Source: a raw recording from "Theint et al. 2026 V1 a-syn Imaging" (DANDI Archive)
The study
Lewy body dementias involve alpha-synuclein aggregates in cortical neurons and impaired visual perception. The authors injected V1 of Thy1-jRGECO1a mice with alpha-synuclein pre-formed fibrils, which seed aggregates, or a control solution, and imaged the awake mice through a cranial window over the following months, to ask how this pathology affects spontaneous and visually evoked activity.

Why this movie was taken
It is one of many recordings, here with drifting gratings, 5 months after injection; the file does not say which injection this mouse got. The mouse is awake and head-fixed; the field is in upper layers of V1. Left: jRGECO1a fluorescence, a red calcium indicator that brightens when neurons and their processes fire; it does not report aggregates. Right: same field, dF/F against each pixel's 30th percentile in the clip, black 0% to white +69%; faint flickering grain is photon noise. By protocol, gratings in one of 8 directions lasted 1 s, with 3 s of gray between; onsets and directions are not in the file. The clip is a 59.6 s excerpt, 150 frames, 0.4 s each (4 raw frames averaged), so fast events are blurred. Frames were rigidly aligned and smoothed; motion in depth and bleaching remain uncorrected. Pixels are 1.1 µm.

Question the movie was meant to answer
Which neurons and processes, if any, change in fluorescence during grating presentation, when, and where in the field?

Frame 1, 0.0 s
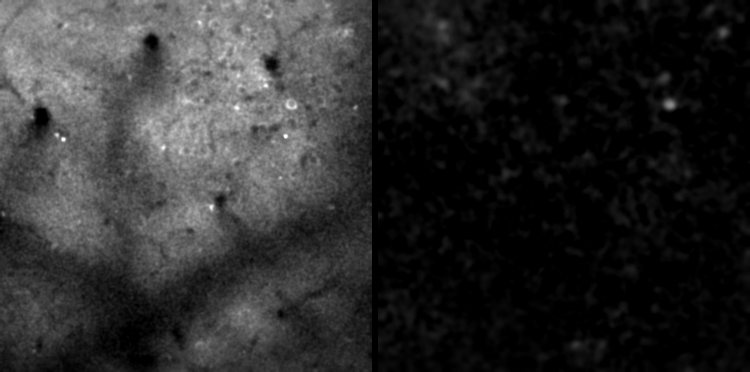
The neurons here are upper-layer cells of mouse V1 that express jRGECO1a under the Thy1 promoter, largely excitatory cells. Spikes open voltage-gated calcium channels, and the sensor brightens as it binds the calcium that enters. The diffuse glow is neuropil, the unresolved mesh of dendrites and axons. Cell bodies, mostly in the upper right, appear as small rings because the sensor fills the cytoplasm but is largely kept out of the nucleus. Blood vessels carry no sensor: the round dark holes are probably vessels diving into cortex, and the broad branching dark band is probably the shadow of surface vessels. The compact bright specks may be sensor or pigment stored in lysosomes rather than active cells.

In other work, V1 neurons respond selectively to grating direction, so each 1 s stimulus should recruit only some of them. The experiment asks whether seeded alpha-synuclein pathology changes that recruitment, although this mouse's injection is unknown.

At this moment the network is mostly quiet, with dF/F near zero across most of the field. The bright ring-shaped soma on the right is modestly above its baseline, as is a spot near the upper-right corner, and the upper-left neuropil is faintly raised. With no stimulus timing, these could be spontaneous or the tail of an earlier response.

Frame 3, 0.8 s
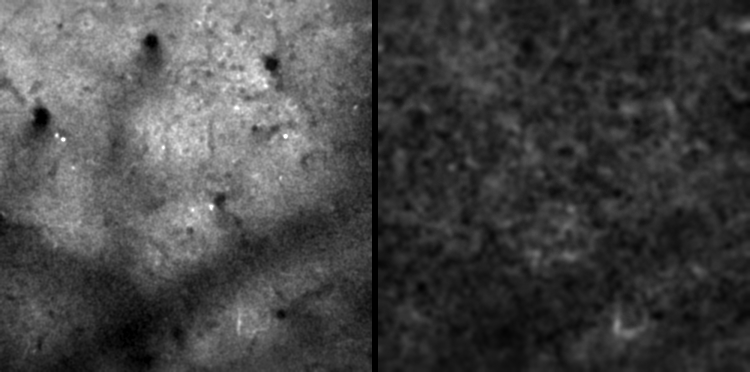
Activity probably rises across the whole local network here. Between 0.4 and 0.8 s mean fluorescence climbs about 13%, and the neuropil goes from near baseline to a diffuse dF/F increase over almost the entire field, strongest in a patch at lower center, just above the vessel shadow. Such a broad rise fits calcium entering many dendrites and axons together, driven by a grating or by a shift in arousal; without onset times these cannot be separated.

Below the shadow, a thin, hooked process lights up within the same frame, while the round vessel and its branches beside it keep their outlines. Across the field, too, the dark vessels stay matched to the frames before. That favors calcium entering a dendrite or axon over the process drifting into focus, although a shift of a micron or so cannot be excluded.

The ring-shaped soma on the right has dimmed since 0.0 s but remains raised, as expected if it was clearing calcium from earlier spikes.

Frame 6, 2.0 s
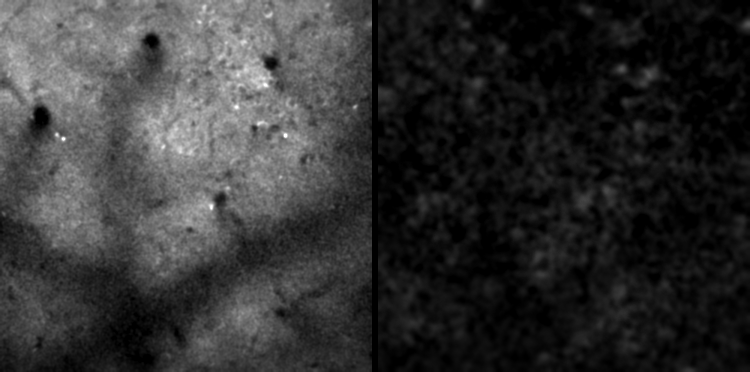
The broad rise turns out to be a transient lasting roughly a second: dF/F stays raised at a plateau across the neuropil at 0.8, 1.2 and 1.6 s, then falls most of the way to baseline by 2.0 s. This fits shared input ending, with calcium then pumped out of dendrites and axons and unbinding from jRGECO1a. The duration suits a 1 s grating, but also a brief arousal change. A fall this fast needs no brain movement: in lightly anesthetized Thy1-jRGECO1a mice, somatic responses in V1 lose half their signal in 110-180 ms after a grating (PMC6181368).

By 1.6 s, small foci stand out above the neuropil in the soma-rich upper right, and a pair beside the vessel there remains at 2.0 s. These are candidate somata or processes with larger or later calcium entry, although vessel-edge motion could mimic one.

The hooked process is brightest at 0.8 s and fades steadily through 1.2 and 1.6 s to baseline at 2.0 s, while the vessel next to it stays the same. That suits a process that responds mainly at the start of the event and then adapts.

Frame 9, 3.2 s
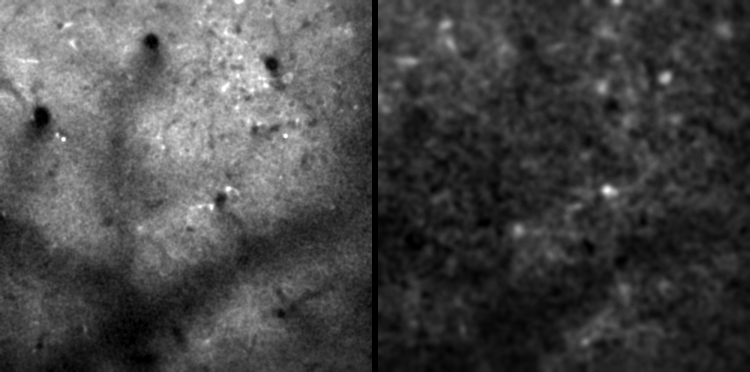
The network stays quiet until 2.8 s, then a second broad rise appears within one 0.4 s frame. Of the earlier pair of foci beside the upper-right vessel, only a faint spot remains at 2.4 s, and it is gone by 2.8 s. At 3.2 s mean fluorescence jumps about 13% and dF/F rises across the neuropil, with the strongest focus beside the central vessel and others in the upper right and upper left. Short, sharp process segments light up at upper left and beside the central vessel.

Dendrites and axons filling with calcium together would explain both the glow and the segments. The dark vessels match the preceding frames as well as usual, so no large depth shift is evident, though a smaller one could contribute where a bright speck in the soma-rich region dims and leaves a dark dF/F spot.

The two rises begin about 2.4 s apart, whereas gratings should start every 4 s, so both cannot be responses to grating onset. At least one probably reflects spontaneous activity, arousal or the animal's movement.

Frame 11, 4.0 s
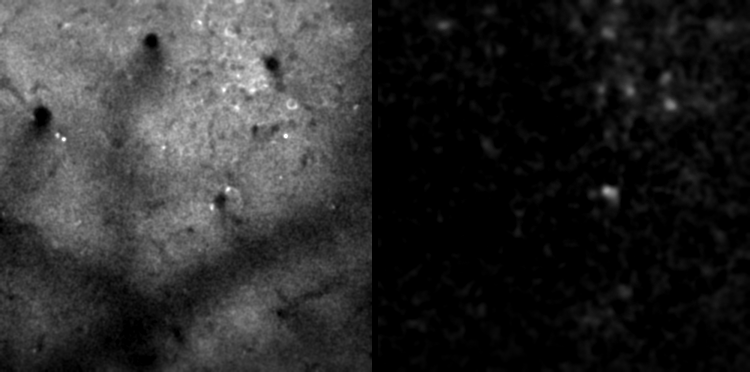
The second broad rise ends almost at once, so whatever shared input drove it was briefer than the first. Neuropil dF/F has largely dropped by 3.6 s and is near or below baseline by 4.0 s, darkest on the left. That speed is within reach of calcium clearance and sensor unbinding. The process segments at upper left and beside the central vessel fade with the neuropil, as they would if they took part in the same activity. By 4.0 s the ring-shaped soma on the right brightens again together with other soma outlines near the top. An active cell's cytoplasm brightens into a ring with this sensor, so the reappearing outlines may mean renewed spiking as readily as a change of depth.

The focus beside the central vessel behaves differently: it persists at 3.2, 3.6 and 4.0 s while the neuropil around it falls. It could be a soma or process holding elevated calcium, but the vessels around it match neighboring frames poorly at 3.6 s, so local movement is a real alternative there. Several weaker foci remain in the soma-rich upper right. None can be assigned to a grating.

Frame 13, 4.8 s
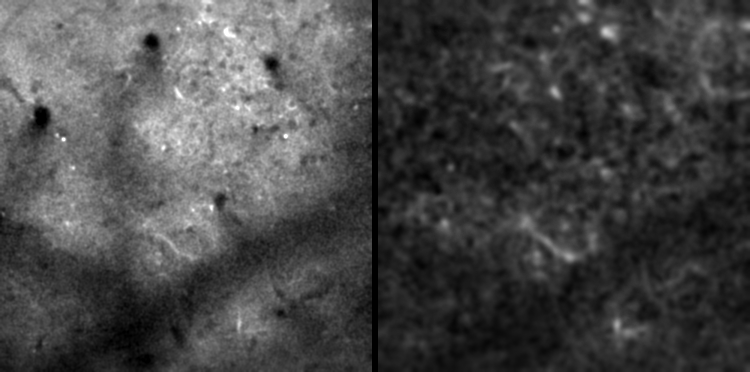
One neuron near the top of the soma-rich region probably fires here, giving the clearest candidate for cellular activity so far. Its dF/F climbs from faint at 4.0 s to saturated at 4.4 s and is weaker but still present at 4.8 s, as expected if spikes admit calcium that is then cleared. The surrounding neuropil stays at or below baseline at 4.4 s, so the signal is local. The ring-shaped soma on the right peaks in the same frame and fades by 4.8 s, and the vessels around it stay put, so it probably fires too. The focus beside the central vessel fades by 4.4 s, so any calcium rise there was brief.

By 4.8 s the neuropil rises almost everywhere. Thin processes light up on both sides of the vessel shadow, including the same hooked process that appeared at 0.8 s. This comes 4.0 s after the first rise, one grating cycle, which makes a shared visual response a good possibility for both. One interval cannot establish it, and the 3.2 s rise does not fit, so that one was probably spontaneous or arousal-related.

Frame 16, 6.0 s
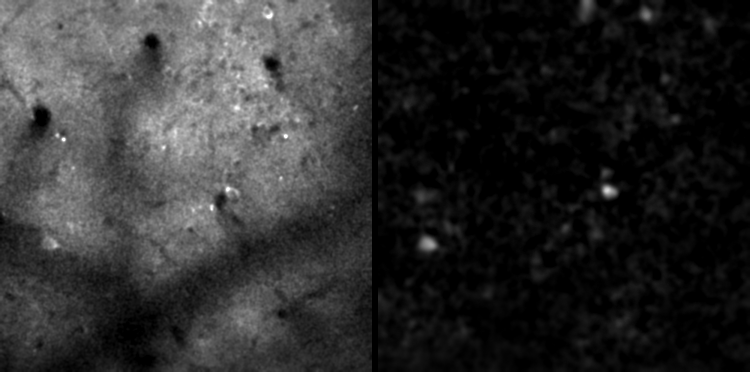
The neurons' shared signal subsides here, leaving a few cell bodies standing out. Neuropil dF/F weakens at 5.2 and 5.6 s, then drops to near baseline by 6.0 s, so this rise again lasts a little over a second, like the one that began at 0.8 s and about as long as a grating. The hooked process below the shadow and the thin processes above it fade over the same frames. Vessel outlines match poorly at 5.2 s, so the brain moves somewhat then, but they recover by 5.6 s.

Two somata rise as the neuropil falls. Beside the central vessel, a small focus at 5.6 s gives way to a bright ring-shaped soma at 6.0 s, and another cell brightens at lower left. The vessels near the central cell match normally at 6.0 s, so spikes admitting calcium are a better explanation than refocusing, though two neighboring cells at slightly different depths could look similar. Both cells brighten as the broad rise ends, so neither can be called a grating response.

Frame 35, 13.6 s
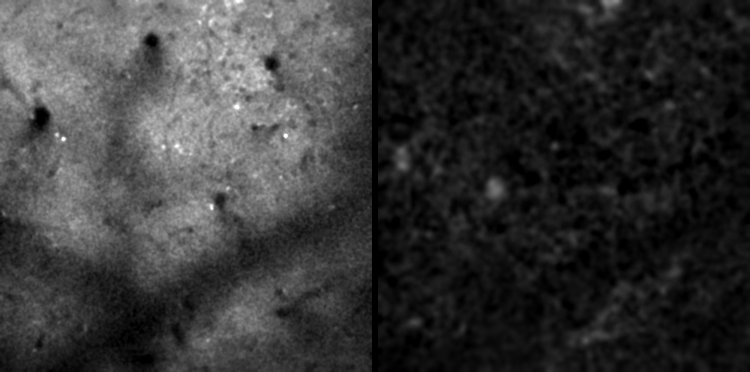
The neuropil now rises and falls with the grating cycle. Broad dF/F elevations run from about 8.0 to 9.6 s and from 12.8 to 13.6 s, with lows between them, deepest at 11.6 s. With the rises at 0.8 and 4.8 s, that makes four in a row spaced about 4 s apart, most of them a little over a second long and ending sharply. Gratings driving many dendrites and axons at once is now the leading explanation, although a movement or arousal that each grating provokes could share the same timing. In other work, neuropil in V1 responds to gratings more reliably than nearby cell bodies do (PMC5519560).

The lower-left cell probably fires at 8.0 s: it jumps to the strongest dF/F in the field, is still bright at 8.4 s and nearly gone by 8.8 s, while nearby vessels stay matched. That quick rise and slower fall fits a burst followed by calcium clearance, starting before the neuropil peak. A streak beside the central vessel at 8.4 s is probably a process.

At 13.2-13.6 s a soft, round soma left of center brightens during the neuropil rise, a first candidate for a grating-driven cell.

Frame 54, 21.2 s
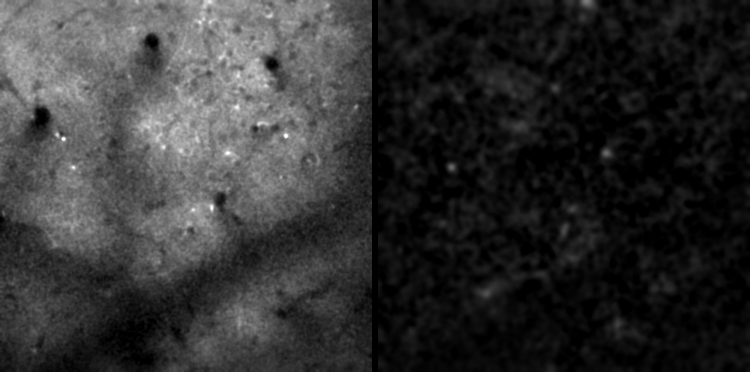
Individual cell bodies take turns standing out between broad neuropil rises that keep to the 4 s cycle. Several foci appear in the right half of the field at 14.8 s. The right-hand ring-shaped soma, just below the upper-right vessel, peaks at 15.2 s and is still bright at 16.0 s against quiet neuropil, and another soma beside the top vessel stands out at 17.6 and 18.8 s. One cell in the upper right brightens at 14.8-15.2 s and again at 19.6-20.0 s, each time fading over the next second. The vessels around it hold still in both episodes, so it probably fires twice; the 4.8 s spacing and its timing outside the neuropil rises argue against a grating response. A short process above the left vessel also flares at 19.6-20.0 s.

From 16.8 to 17.6 s the neuropil is raised by about 12%, then falls by 18.0 s, and at 20.8 s it rises again briefly. The hooked process below the shadow lights up both times, as it did at 0.8 and 4.8 s, while the vessel beside it does not change. A process driven by each grating is more likely than tissue movement. By 21.2 s the prominent somatic foci have faded.

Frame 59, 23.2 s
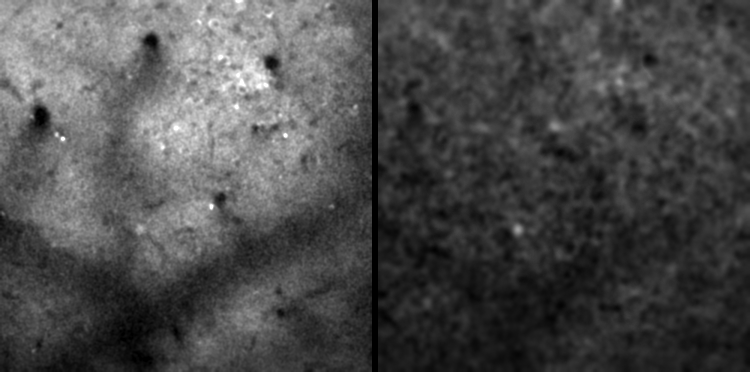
The local network stays fairly quiet until 22.8 s, then neuropil dF/F rises almost everywhere within one 0.4 s frame, by about 13%, most clearly in the soma-rich upper right and weakly below the vessel shadow. Dendrites and axons taking up calcium together could do this: the two upper vessels stay dark in dF/F and the persistent bright specks do not brighten in step, which argues against a uniform brightness change. The rise comes 2.4 s after the last cycle-locked one, at 20.8 s, as the 3.2 s rise did after 0.8 s. It therefore falls in the gray interval and is probably spontaneous or arousal-related rather than a response to grating onset. The hooked process, which accompanies the cycle-locked rises, stays dark.

Before that, a compact profile beside the central vessel and the right-hand ring-shaped soma brighten at 22.0 s and fade by 22.8 s. The vessels match well at 22.0 s, so brief calcium entry is likely, outside the expected grating window.

A small focus left of and below the central vessel appears at 22.4 s in quiet neuropil and is brightest at 23.2 s, another candidate for calcium entry.

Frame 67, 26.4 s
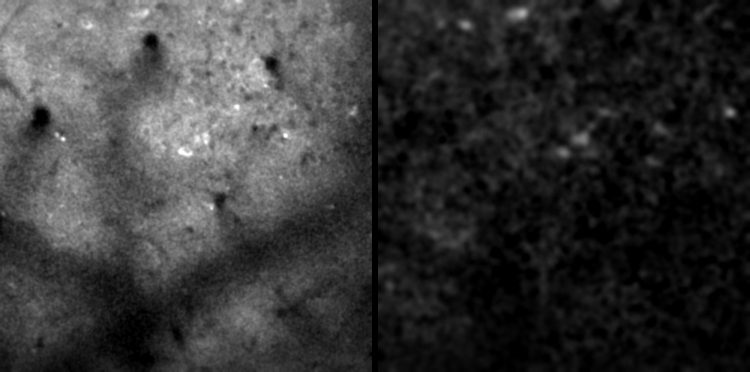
The local network goes through its strongest shared rise so far, and on the grating schedule. The 23.2 s rise ebbs by 24.0 s; dF/F then climbs in the upper left at 24.4 s, spreads almost everywhere by 24.8 s, and holds a plateau at 24.8, 25.2 and 25.6 s before falling. That is the duration and phase of the rises at 0.8, 12.8 and 16.8 s, and the hooked process below the shadow lights up again at 24.8-25.2 s. The 23.2 s rise, less than 2 s earlier, must have another cause. A patch of neuropil left of center, above the vessel shadow, peaks at 25.2 s and fades gradually, still faint at 26.4 s, as if local dendrites and axons keep receiving input or clear calcium more slowly there.

A soma cut by the top edge brightens from 24.4 to 25.2 s and then declines, so it may fire with the neuropil. The soma left of center that brightened at 13.2-13.6 s is raised again at 25.2-25.6 s, three cycles later, strengthening it as a possible grating-driven cell. By 26.4 s central and upper-left somata stand out as the neuropil falls, probably through firing of their own.

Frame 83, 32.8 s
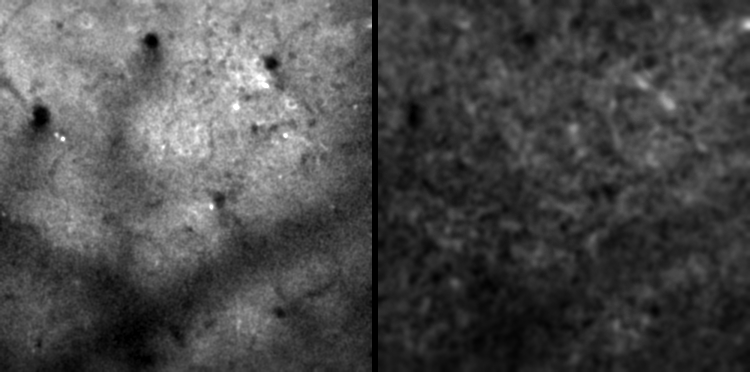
The local network swings from a field-wide low to renewed activity, with two somata as strong candidates for firing. At 27.6 s the neuropil falls below baseline almost everywhere; persistent specks keep their brightness, so this is not a dimmer image but reduced shared input or a different depth. An oval soma in the soma-rich upper right begins to brighten at 28.0 s, saturates at 28.4 s, is a dim ring at 28.8 s and is gone by 29.2 s. The speck at its edge and the vessels close by look the same before and after, so spikes followed by calcium clearance fit better than defocus. The right-hand ring-shaped soma then peaks at 29.2 s and decays over the next second.

Neuropil rises at 28.8-29.6 s, on the grating schedule, and again at 32.4-32.8 s, on schedule too. A further rise at 30.8-31.2 s falls between gratings. The soma left of center brightens a third time at 28.8-29.6 s, again within the expected grating window.

A V-shaped focus hugging the upper-right vessel lasts from 29.6 to 31.6 s. Its dark partner at 29.6 s favors vessel-edge displacement, though a perivascular cell or process could contribute.

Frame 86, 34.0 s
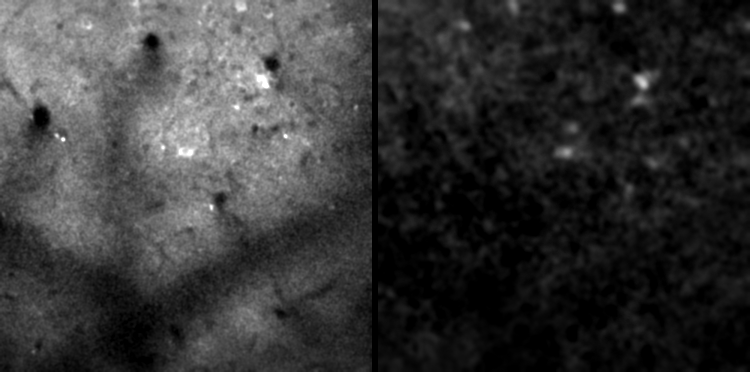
A neuron beside the upper-right vessel probably fires strongly here, along with much of the surrounding network. At 33.2 s its compact profile jumps from faint to saturated dF/F while the neuropil is near its peak, mostly above the vessel shadow. The cell stays bright at 33.6 s and is dimmer but still sharply outlined at 34.0 s, as neuropil falls to near baseline. A fast rise and slower fall, outlasting the neuropil, fits a burst of spikes followed by calcium clearance, and makes this one of the stronger candidates for firing so far. The vessels stay well matched at 33.2 s, which argues against a jump in depth.

Other cells change in different directions: the right-hand ring-shaped soma fades by 34.0 s as somata near the top sharpen, and near the field's center a focus brightens at 33.2 s above a bent process that gives way to a compact profile by 33.6 s. Cells taking turns would look like this, though small depth differences could add to it.

The neuropil rise from 32.4 to 33.6 s falls on the 4 s schedule and ends abruptly, as most earlier cycle-locked rises did, so a grating response is likely.

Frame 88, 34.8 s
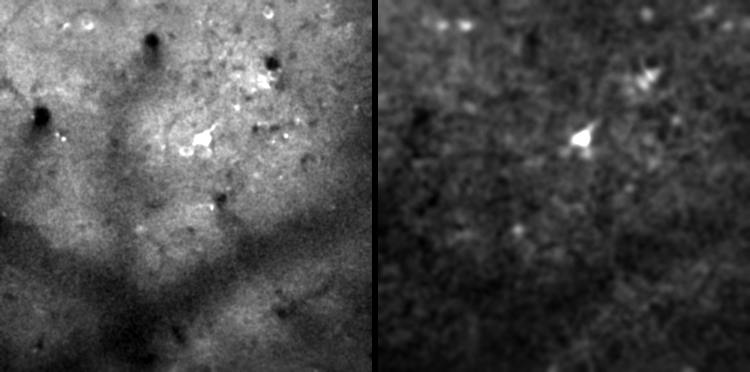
A neuron near the center of the field probably fires strongly here. At 34.0 s only a weak spot lies near its position; by 34.4 s a wedge-shaped soma with a tapering process, probably a proximal dendrite, is moderately bright, and by 34.8 s the soma saturates dF/F. Sustained spiking could build up calcium this way over two frames. The neuropil is still low at 34.4 s, so the cell's rise precedes the broad rise at 34.8 s.

Two ring-shaped somata touching this cell also brighten at 34.4 s, and others appear at upper left. Rings are how active cells look with this sensor, and the nearby dark vessel and bright speck keep their shape, so focus need not be involved. The adjoining lower-left soma weakens in dF/F as the wedge-shaped one saturates, favoring selective firing, though cells at slightly different depths could also diverge.

A correction: the signal beside the upper-right vessel shifts and splits into fragments, so its slow fall is weaker evidence of calcium clearance than I suggested.

The 34.8 s neuropil rise comes between gratings, about 2 s after the scheduled one, and so is probably spontaneous.

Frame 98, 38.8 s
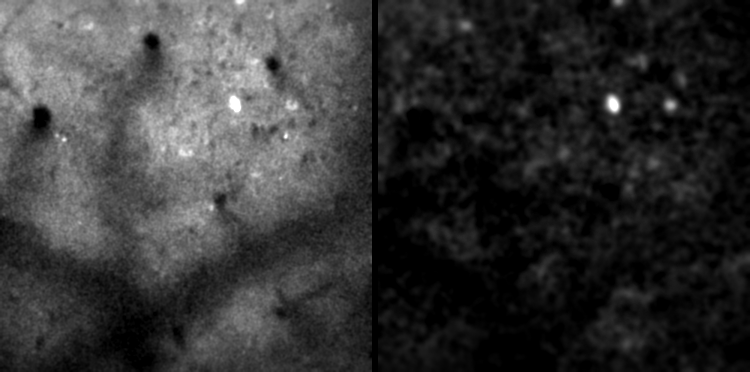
A neuron below and left of the upper-right vessel probably fires repeatedly, making it the strongest candidate yet. This oval soma, the one that flared at 28.4 s, saturates dF/F at 35.6 s, at 36.4-37.2 s and again at 38.4-38.8 s, dimming in between. At 36.0 and 38.0 s its outline stays visible, so it has not simply left the plane, and nearby vessels do not change with it. It saturates both when neuropil is raised (36.8 s) and when it is low (38.8 s). Bursts beginning at 35.6, 36.4 and 38.4 s cannot all follow grating onsets. The right-hand ring-shaped soma appears with it at 35.6 and 38.8 s but not at 36.8 s.

The central neuron fades from 34.8 to 36.4 s, compatible with calcium clearance, and returns briefly at 37.6 s.

The neuropil rise from 36.8 to 37.6 s is among the strongest in the movie so far and falls on the grating schedule. It lights up branching processes near the vessel shadow, including the hooked one at its brightest, then collapses by 38.0 s. The vessel pattern is steady throughout, so processes responding together to a grating is a better explanation than tissue movement.

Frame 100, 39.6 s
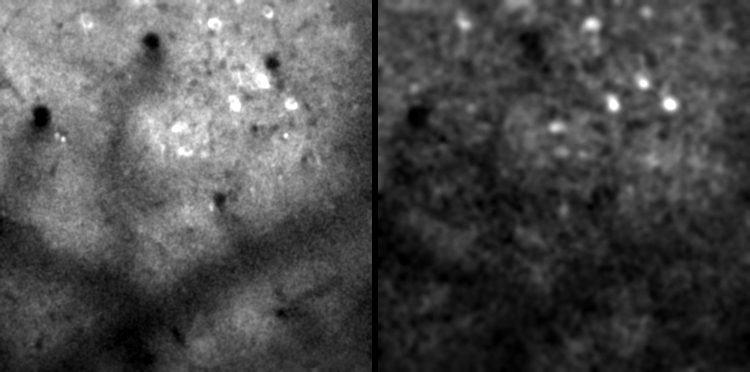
Several neurons in the soma-rich region now brighten together. The oval soma stays saturated at 38.8 and 39.2 s, then shrinks to a smaller bright core by 39.6 s as its profile dims to a ring, which fits calcium beginning to clear after sustained spiking. Meanwhile the right-hand ring-shaped soma climbs from moderate to saturated dF/F, and cells beside the upper-right vessel, near the top, at upper left and near the center join at 39.6 s.

The vessel pattern at 39.2 and 39.6 s matches neighboring frames at least as well as usual, so joint firing is the likelier cause, and the oval cell's opposite course shows that individual cells follow their own timing. Neuropil dF/F rises mainly above the vessel shadow, compatible with shared local input. It comes 2.8 s after the scheduled rise at 36.8 s and before the next is due, so this collective episode is probably spontaneous or tied to arousal or movement rather than to a grating.

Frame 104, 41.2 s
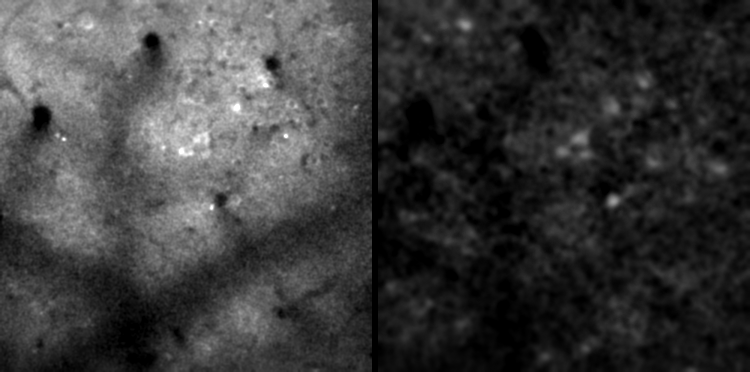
Three neurons in the soma-rich region probably finish a period of raised firing here. The right-hand ring-shaped soma and the cell beside the upper-right vessel stay strongly elevated from 39.6 to 40.4 s, even as neuropil dF/F weakens, so their signal outlasts the shared input. The oval soma has been fading since 39.6 s and is only faintly raised by 41.2 s, although its compact profile remains. The right-hand soma drops by more than half between 40.4 and 40.8 s and is a faint ring by 41.2 s. In other work, jRGECO1a signals in Thy1 mice halve in under 0.2 s (PMC6181368), so calcium clearance alone could do this.

The animal probably moves here: at 40.0 s specks, somata and vessels all smear in one direction, the worst-matched frame of the movie so far, with slight smearing again at 40.8 s. The collective firing just before may belong to the same bout of movement or arousal. The neuropil rise at 40.8 s falls on the grating schedule and the hooked process brightens with it, but the movement makes it one of the less trustworthy responses. By 41.2 s central somata and a cell beside the central vessel stand out.

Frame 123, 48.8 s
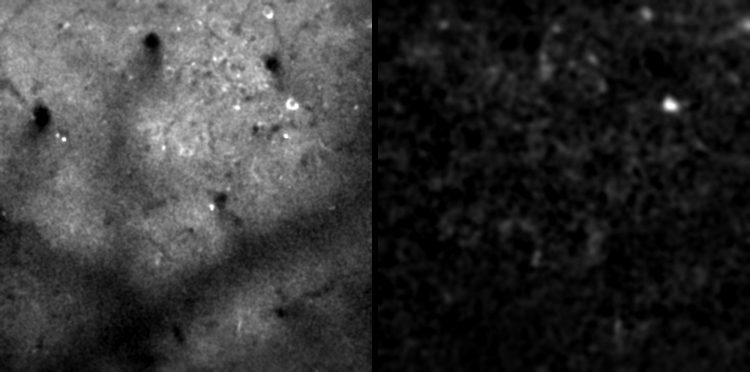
Individual neurons take turns standing out while the neuropil swings from its deepest low to a large rise. From 43.2 to 44.4 s neuropil dF/F falls below baseline everywhere, yet two central somata and a ring-shaped cell lower on the right stay clearly raised, so their signal is cell-specific. Persistent specks keep their brightness through the low, so the image has not simply dimmed; reduced input or a depth change, suggested by poorly matched vessels at 43.6-44.4 s, remains. At 44.8 s, on the grating schedule, mean fluorescence jumps about 20% in one frame and climbs to 45.6 s, and the soma left of center brightens with it, its fourth rise in the expected grating window.

The ring-shaped soma below the upper-right vessel is very bright at 45.6-46.4 s, fades step by step to baseline by 48.0 s, then jumps back to full brightness at 48.8 s. The gradual fade fits calcium clearance and the second jump a new burst, this time as the next scheduled rise begins. Another upper-right cell peaks at 47.2 s in quiet neuropil and was also active at 14.8 and 19.6 s.

